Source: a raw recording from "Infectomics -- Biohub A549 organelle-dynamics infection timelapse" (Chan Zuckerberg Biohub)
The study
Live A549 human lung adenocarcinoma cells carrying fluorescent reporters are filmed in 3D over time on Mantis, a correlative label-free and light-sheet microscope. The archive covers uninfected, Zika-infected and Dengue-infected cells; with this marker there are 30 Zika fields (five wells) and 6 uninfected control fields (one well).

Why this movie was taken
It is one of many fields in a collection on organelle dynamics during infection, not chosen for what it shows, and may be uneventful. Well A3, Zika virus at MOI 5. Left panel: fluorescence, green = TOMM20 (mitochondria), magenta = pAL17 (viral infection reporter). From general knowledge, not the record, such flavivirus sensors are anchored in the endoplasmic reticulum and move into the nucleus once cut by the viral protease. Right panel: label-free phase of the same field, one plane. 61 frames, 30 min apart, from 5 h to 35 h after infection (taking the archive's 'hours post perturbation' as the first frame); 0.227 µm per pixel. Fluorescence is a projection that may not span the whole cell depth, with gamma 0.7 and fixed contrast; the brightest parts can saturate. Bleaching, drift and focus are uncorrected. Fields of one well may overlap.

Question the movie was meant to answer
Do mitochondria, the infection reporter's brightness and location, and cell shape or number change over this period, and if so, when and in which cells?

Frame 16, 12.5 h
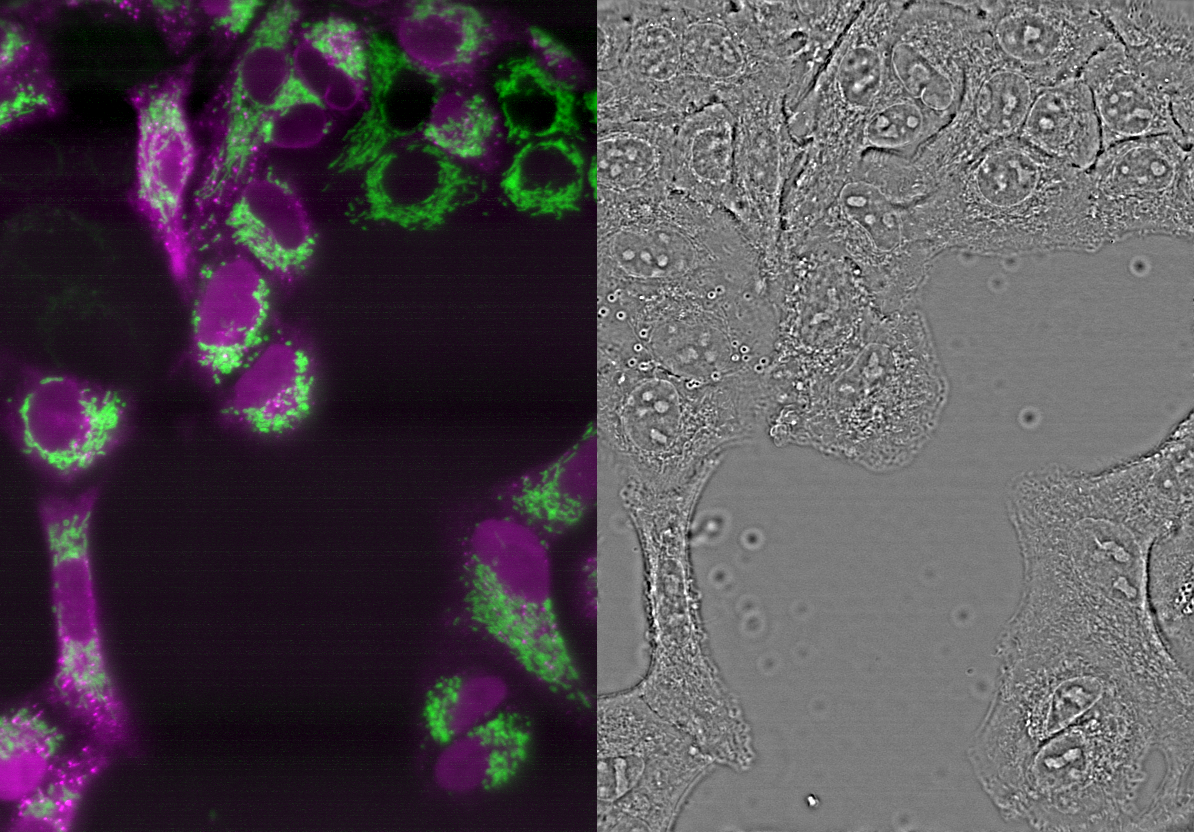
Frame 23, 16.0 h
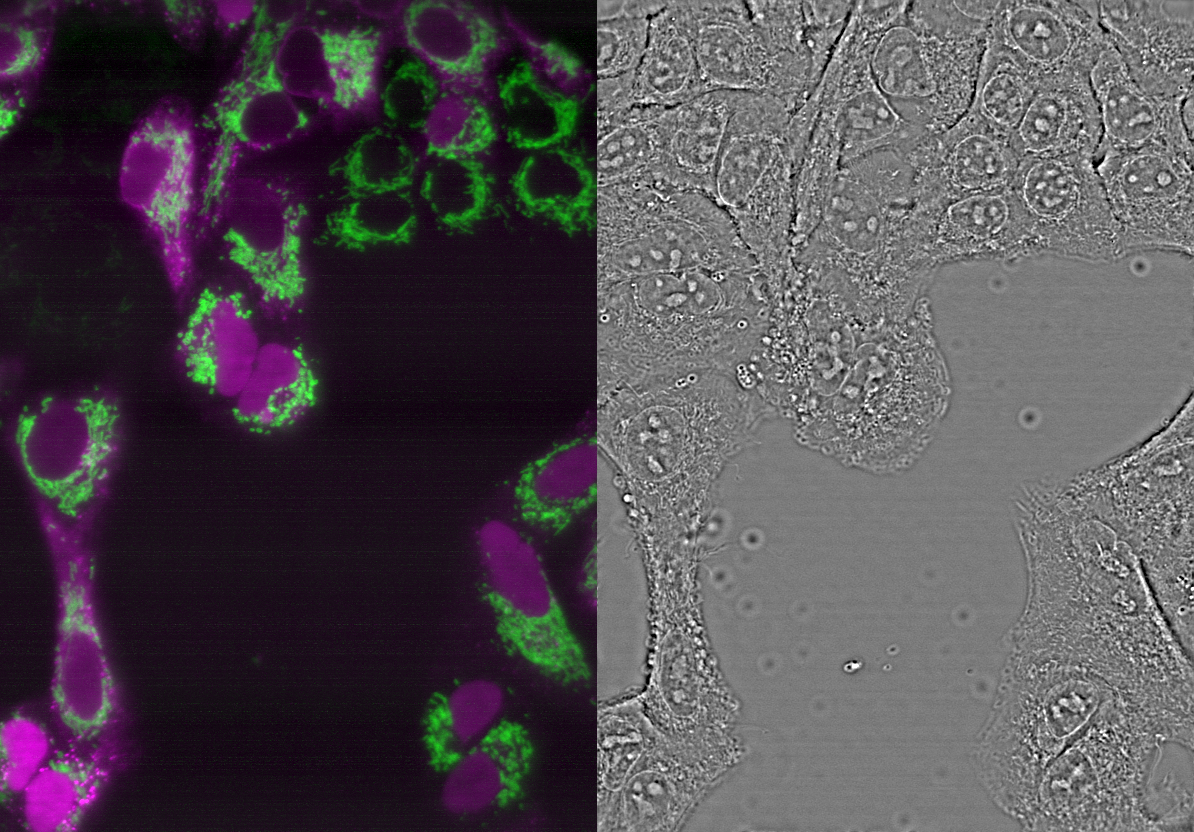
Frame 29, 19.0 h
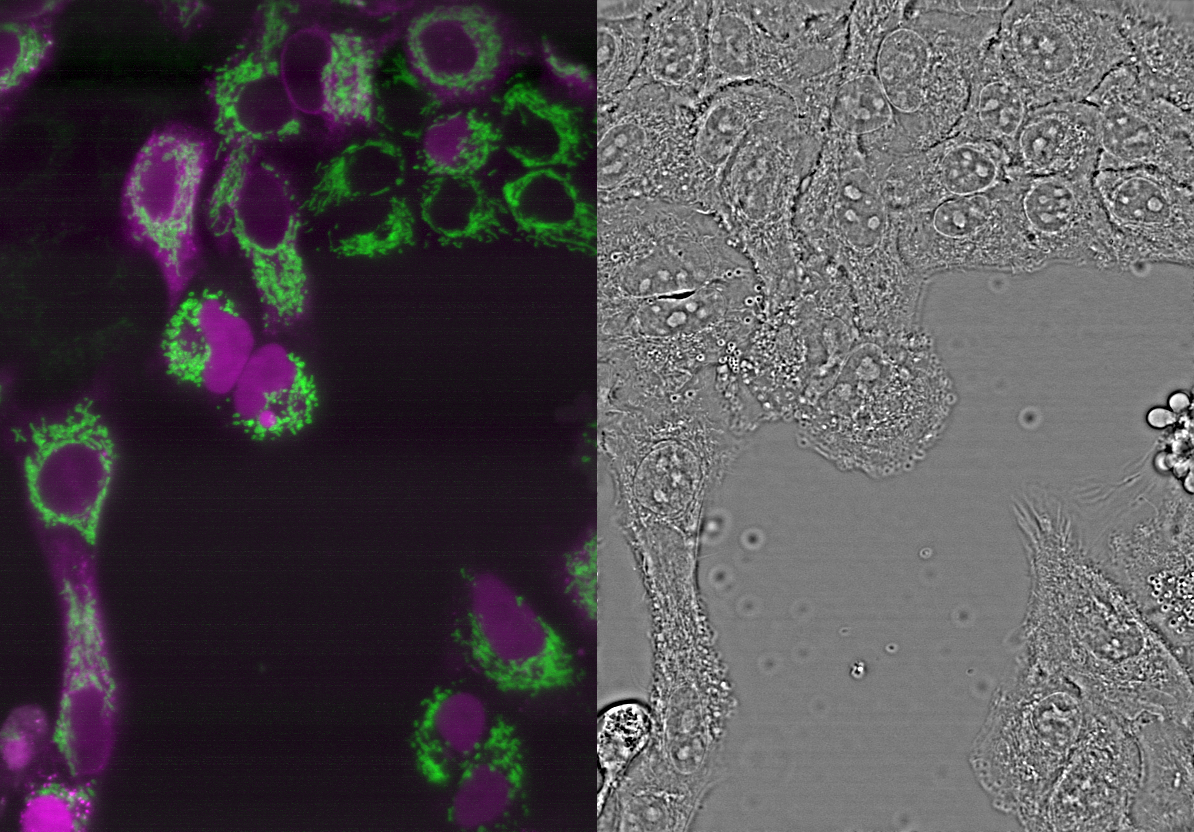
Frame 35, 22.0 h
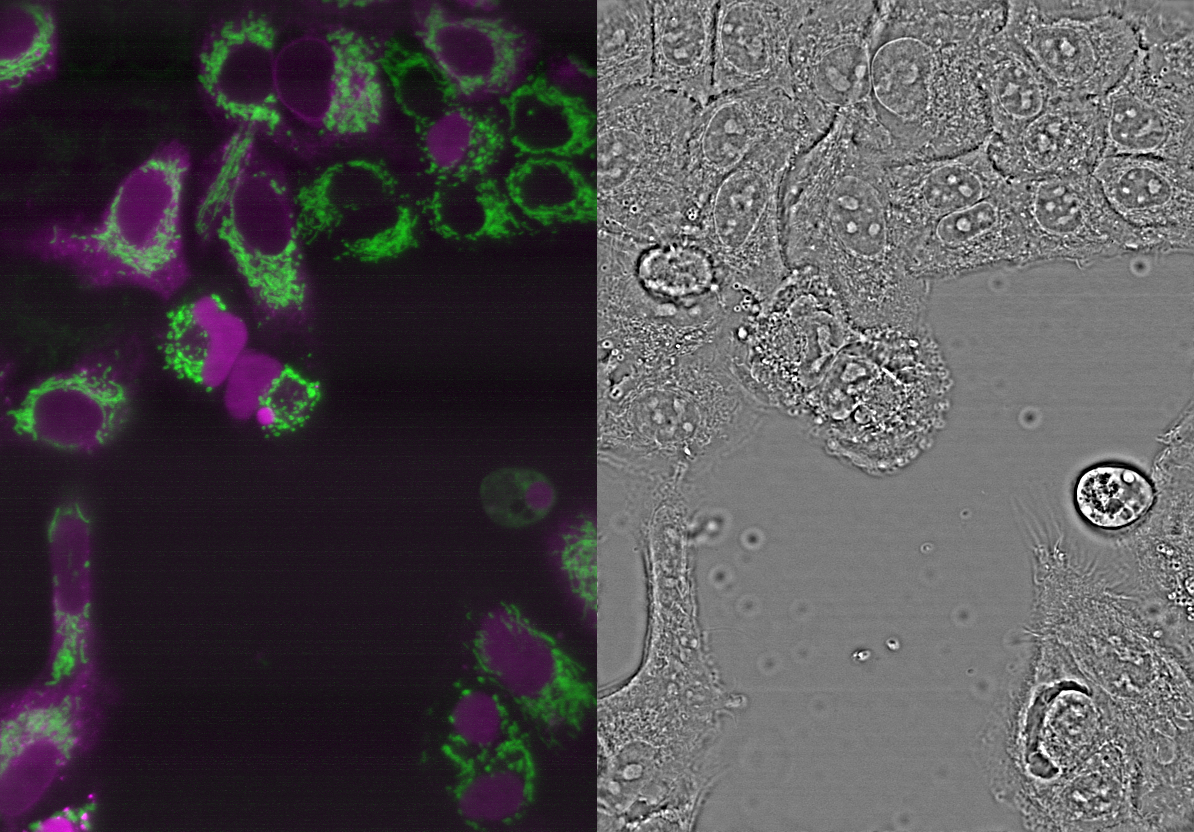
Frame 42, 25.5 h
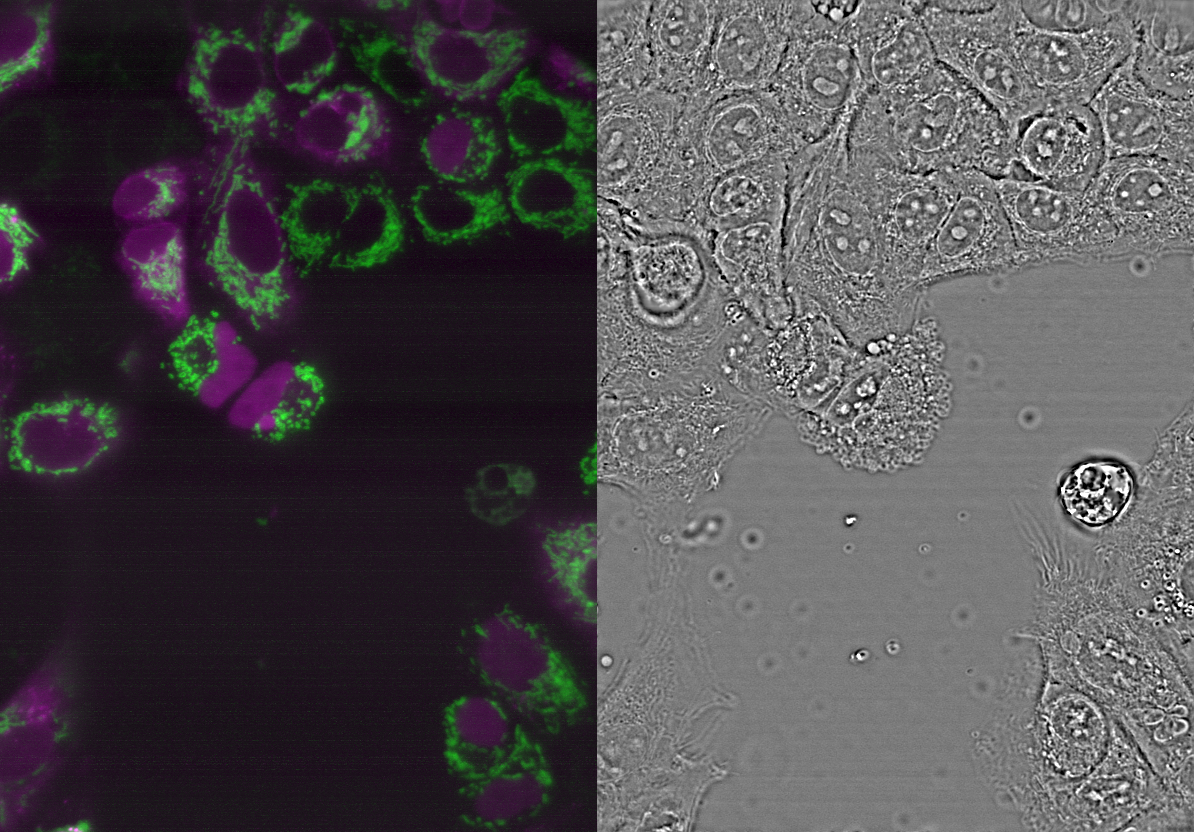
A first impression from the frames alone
PAL17 location, not brightness, separates cells that die from cells that divide. Seen: all four reporter-positive cells that visibly die (about 18.5, 18.5, 26 and 28 h) had pAL17 mostly in the nucleus beforehand. No shifted cell is seen to divide, while unshifted reporter-positive cells divide near 20, 24 and 27 h. One dying cell across the gap had only moderate nuclear brightness. Inference: protease activity may mark a committed state with cell-cycle arrest. Alternatively, arrested or stressed cells may simply accumulate nuclear sensor. Few cells support this.

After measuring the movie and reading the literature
Cells with nuclear Zika sensor can still divide
In one field of Zika-exposed cells all four sensor-carrying cells that died had the sensor in the nucleus first, but in two other wells two such cells divided, and at least one cell died without it, so sensor location does not cleanly separate dying from dividing cells.

The claim needs a comparison of death and division per hour in shifted and unshifted cells. That was not achieved, and a cleavage-dead sensor, inhibitor or viral stain is not in the data. What can be tested is the absolute rule, and it fails.

In the main field the reader was right about what is visible. Four of four reporter-positive deaths followed nuclear accumulation of the sensor (ratio 2.4-4.3 at last measurement), while three measured dividing cells lay between 0.3 and 1.25, and brightness overlapped. But two other shifted cells in that field were still present at the end, one with two shifted nuclei for about 22 h.

In A4 a cell whose ratio climbed from 1.9 to 3.9 over five hours rounded up, let its sensor spread, split, and refilled both daughter nuclei within about an hour. In B3 a cell with a filled nucleus, though a modest ratio of 1.2-1.95 because of its bright cytoplasm, did the same and gave two unequal daughters. A third, weakly shifted cell also divided. One daughter of each clear division later died. Conversely, an A4 cell with a dark nucleus (0.4-0.5) collapsed, and about four further apparent unshifted deaths were seen at low magnification. Counted by eye, shifted deaths were at least 11 over four Zika fields (4, 3, 3 and 1), so an association with death is plausible, but in A4 it may be absent or reversed.

The shift itself depends on infection as far as one control well can show: 0 and 1 weak tracks in two control movies against 6-34 in Zika movies, although 8 and 11 h of control detections did exceed ratio 2. Published ER-anchored sensors of this kind are not released in mock cells or by an inactive protease; that pAL17 works this way is general knowledge.

The projection may not span the cell, the contrast is fixed and the phase is one plane. These could shift a ratio or hide a faint event, but cannot produce rounding, cytokinesis and refilling of two nuclei, or the collapse of a cell in both channels. Measurement was by hand and unblinded.

The likeliest account is that the shift marks infected cells, some of which die and a few of which still divide. A committed, arrested state is not supported. Division with progeny death in Zika-infected cultures is known in neural progenitors, and infection-dependent shift is known for a sister reporter. What remains new is small: two sensor-shifted A549 cells completing division.

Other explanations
1. Committed arrested state (first reader): for, 4 of 4 deaths in the main field; against, 2 clear divisions of shifted cells, survivors to the end, 1 measured unshifted death. 3%.
2. Uncleaved or nonspecifically released sensor gathering in stressed nuclei: for, no cleavage-dead sensor here; against, almost no shift in 2 controls and no translocation with inactive protease in print. 10%.
3. Time and resetting: shifted time is mostly late, when deaths are expected anyway, and division spreads the sensor for 0.5-1.5 h. This could make all or part of the apparent association with death and with low division. Not tested. 30% as the main reason.
4. No real association with death outside the main field, where 4 deaths is few: for, up to 4 unshifted deaths in A4 against at least 1 shifted; against, at least 3 shifted deaths in B3 with no unshifted death noticed there. 25%.
5. Projection or fading artefact making the shift: a thick nucleus in a projection or fading cytoplasm can raise the ratio; against, controls fade too, unshifted neighbours keep dark nuclei in the same frames, and nuclear signal itself rises in the A4 divider (0.37 to 0.48). 3%.

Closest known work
Nearest: PMC9640912 (passages opened): FlavER, an ER-anchored nuclear-targeted flavivirus reporter. Dengue in U2OS gives nuclear shift from about 8 h, none in mock, none with inactive protease. Same principle and infection dependence; other virus and cells; the passages read do not link shift to division or death. Left as new: only that two sensor-shifted cells complete division and regain the signal in both daughters.
PMC12336820 (passages opened): same reporter family, cleavage by ER subdomain; no fate analysis in passages read.
PMC5180086 (passages opened): live imaging of Zika-infected neural progenitor cultures; cells divide, with more abnormal mitoses and death of progeny. This already shows division and progeny death in infected cultures; it lacks a protease sensor and uses other cells.
PMC7349056 (passages opened): Zika in A549; apoptosis and blebbing at 4 days mainly without RIG-I; bulk.
PMC5133962 (start of abstract only): Zika causes cell-cycle arrest and apoptosis in neural progenitors.

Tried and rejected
Automatic segmentation and tracking broke tracks and included edges and debris (main tracks 3 and 4), so no survival curve was made. An estimate that about 600 shifted-nucleus hours should hold some 20-25 divisions was dropped as evidence: it needs an assumed cycle time and unvalidated detections. Two nuclear pairs in B4 that looked like divisions showed no rounding or loss of nuclear signal and were rejected. A montage to verify further unshifted deaths at higher magnification could not be shown, so they remain apparent only.

